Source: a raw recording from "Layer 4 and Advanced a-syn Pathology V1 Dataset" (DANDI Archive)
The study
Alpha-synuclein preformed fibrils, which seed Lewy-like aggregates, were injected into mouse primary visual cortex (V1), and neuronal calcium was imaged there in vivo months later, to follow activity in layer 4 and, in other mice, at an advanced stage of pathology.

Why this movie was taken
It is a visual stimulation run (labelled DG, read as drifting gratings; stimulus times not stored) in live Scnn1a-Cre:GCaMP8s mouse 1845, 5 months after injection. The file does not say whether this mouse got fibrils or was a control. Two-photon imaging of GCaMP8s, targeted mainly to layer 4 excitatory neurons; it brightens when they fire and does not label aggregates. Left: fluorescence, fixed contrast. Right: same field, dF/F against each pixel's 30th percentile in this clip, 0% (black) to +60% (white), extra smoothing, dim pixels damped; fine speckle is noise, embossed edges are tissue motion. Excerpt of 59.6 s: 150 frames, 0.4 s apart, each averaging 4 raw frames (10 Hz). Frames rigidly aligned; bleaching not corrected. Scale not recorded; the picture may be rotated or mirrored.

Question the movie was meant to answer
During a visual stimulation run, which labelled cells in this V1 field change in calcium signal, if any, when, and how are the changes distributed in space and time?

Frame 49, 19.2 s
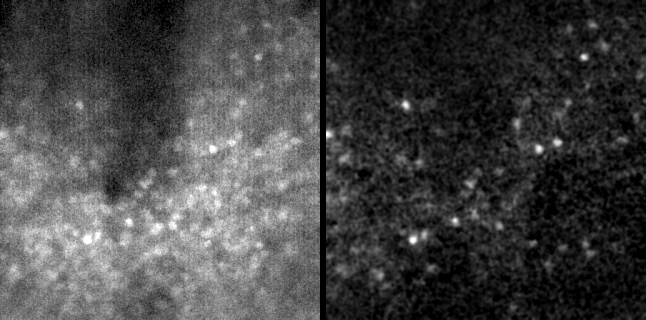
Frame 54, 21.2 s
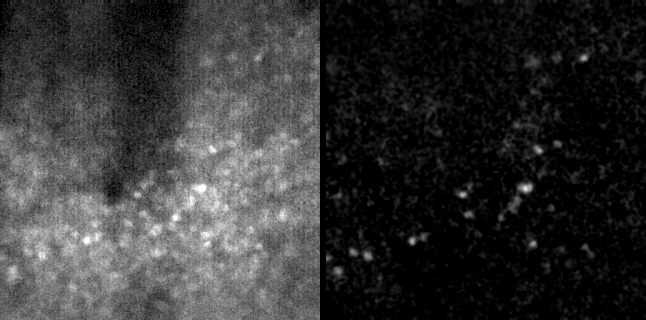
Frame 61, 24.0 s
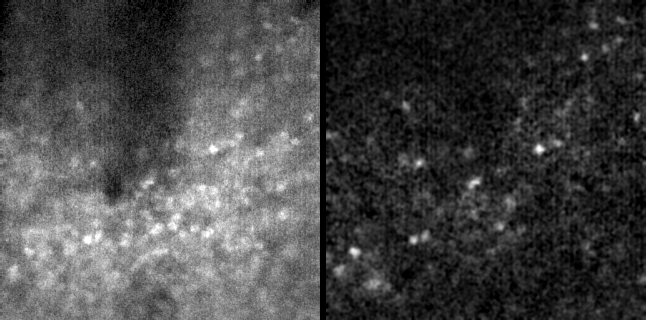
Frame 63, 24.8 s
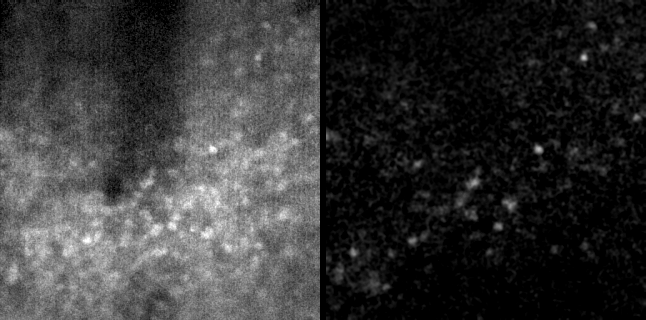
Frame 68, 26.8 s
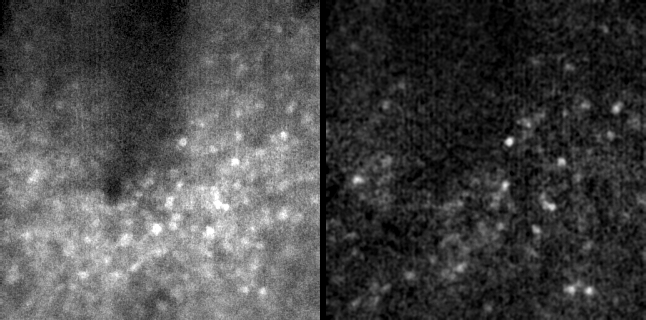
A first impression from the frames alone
Within each cycle the active zone seems to move across the field as a band. Seen in the sheets: on the right side, active somata lie high in the field at 18-21 and 42-44 s, at middle height at 27-28 and 50-52 s, and low, in the arc and lower-right cells, at 34-36 and 56-58 s. The notes call the active cells intermixed; this is a weaker large-scale order laid over that mixing, with exceptions (some upper cells are active with the arc). Inference: a tilted focal plane moving slowly in depth would sweep a band in this way. So would a stimulus crossing retinotopic space, or a slow travelling wave of excitability.

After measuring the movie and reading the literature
Repeating cell sequence with weak drift across field
Brain cells in this field take turns in a repeating order, and the diffuse glow between them tends to peak later toward the lower right, but individual early and late cells are so mixed together that the apparent moving band is only a weak trend whose cause this clip cannot show.

What cannot be tested comes first. The file has no stimulus times, z-stack, retinotopic map or behaviour, so the cause of what follows is open.

Cells here fire in a repeating order. Of 234 cells, 197 keep their phase within 60 degrees between the second and third cycles, where shuffling gives 84, and 110 keep it through all three. The cycles last about 13, 22 and 22 s, with limits chosen from the data. Four of the five other movies also exceed chance on a two-cycle search, but much more weakly (0.23-0.47 against 0.74).

The reader saw the active zone on the right move from high to low twice. The mean position of active cells does that (p=0.018), though p is 0.09 once the choice of half and axis is counted. In my first draft I rejected the band because cell phases showed no plane. Those traces had the local surround removed, which hides signal shared by neighbours. Without that step, right-half somata show a weak plane, R 0.31-0.35, later toward the lower right in all three cycles. It falls to 0.19-0.25 when 70% of the surrounding background is removed. The background itself carries the stronger order: R 0.84, 0.78 and 0.60 around right-half cells, and over the whole field one direction in three of three cycles, p=0.005 against shifted maps. None of the five other movies keeps one direction so.

Against this, a few smooth patches can mimic a plane. The same shifted-map test within the right half alone gives p=0.235, and unsubtracted somata do not pass a conservative version (p 0.30-0.96). Cells of any one phase spread over much of the field height. So the band is a weak, mostly background trend over intermixed cells, not a front that recruits cells in turn.

None of the reader's causes is established. Depth motion gains from a phase-linked change in background structure (0.91-0.94 against about 0.98) and a brightness dip at a cycle boundary. It loses because the change is in proportion to activity as in other movies, dim spots are not broader, and the two transitions recruit different cells. A retinotopic stimulus suits smooth background with scattered cells but not the uneven cycle or the gratings label. A travelling wave remains possible.

Nearest in print is the entorhinal sequence paper, which looked for sequences in visual cortex and found none (PMC10781645). What would be new is a V1 sequence with a directed background, but from one minute in one field, with no link to fibrils shown.

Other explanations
Needed tests that cannot be run: stimulus times, z-stack, retinotopic map, running and pupil.
1. Tilted plane moving in depth (about 15%). For: non-cell structure in opposite phases correlates 0.91-0.94 against 0.975-0.98 in matching phases (other movies 0.94-0.99); absolute background change 0.018-0.019 against 0.010-0.011; small residual y shift at 22 s (R2 0.09). A 20% brightness dip falls at 37.6-38.8 s, a cycle boundary. Against: background change is the same share of cell change as in other movies (0.47; others 0.43-0.61); dim spots are not broader (rim/centre 0.31 low, 0.33 high); opposite transitions recruit different cells (r -0.25, -0.32), unlike to-and-fro motion. One-way drift with flyback survives this. Sensitivity to depth is not calibrated.
2. Stimulus crossing retinotopic space (about 10%). For: smooth background, scattered somata. Against: session labelled gratings; a 0.25 Hz modulation (population power 2.9 times neighbours) coexists; cycle length about 13, 22, 22 s.
3. Slow travelling wave (about 10%). For: one background direction in 3 cycles. Against: somata only weakly follow.
4. Chance alignment of a few smooth patches (within the best explanation): right-half p 0.235, corrected p 0.09; whole-field p 0.005 is against it.
5. Ordered grating directions driving tuned cells could give the sequence but not a gradient by itself; uneven cycle length is against a fixed schedule. Open.

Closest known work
PMC10781645 (passages opened), nearest: minute-scale sequences in entorhinal cortex. Same: slow recurring order, phases anatomically intermingled. Different: mice in darkness; no travelling gradient there; 19 visual cortex sessions in 3 mice had slow periodic cells but no sequences. Left as new: a repeating order in V1 during a visual run, with a directed background gradient, in one 60 s clip.
PMC5519560 (passages opened): V1 neuropil with gratings is spatially coherent and, in quiet wakefulness, correlated with adjacent cells' coding. Same: cells here share phase weakly with local background (mean cosine 0.29, shuffle 0.08). Different: layer 2/3, no slow cycle or sweep.
PMC7318612 (abstract opening only): z-motion correction by reference volume, the missing test.
PMC8643497 (abstract opening only): cortical dysfunction after striatal alpha-synuclein seeding.

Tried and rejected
My first negative (surround-subtracted cells) was withdrawn as the sole basis: the subtraction hides shared local signal. Pair phase similarity was at chance beyond 12 px with subtraction but 0.17-0.19 at 12-18 px, fading by 75 px, without it. Plane direction for subtracted cells kept for repeatable phase flips between fits. Reverse playback: matching cycles 2 and 3 gives 0.40 forward, -0.20 reversed. But the late-to-early transitions at 16 and 38 s do not resemble each other (r 0.04), against a clean closed cycle. Global brightness has R2 0.07 at 22 s. Saturation 0.1% of pixels, no duplicated frames. Rise 3.2 s against fall 3.6 s: uninformative. 30% of cells near zero contrast when off (17-18% in three other movies): undecided, would suit depth motion. PROCESSING: rigid alignment, 4-frame averaging and fixed contrast cannot create an ordered 22 s sequence; fluctuations phase-locked to the 10 Hz sampling could alias to slow periods; the right panel's percentile baseline was not used for phases. The clip is 60 s of a 150 s recording, so persistence is unknown.

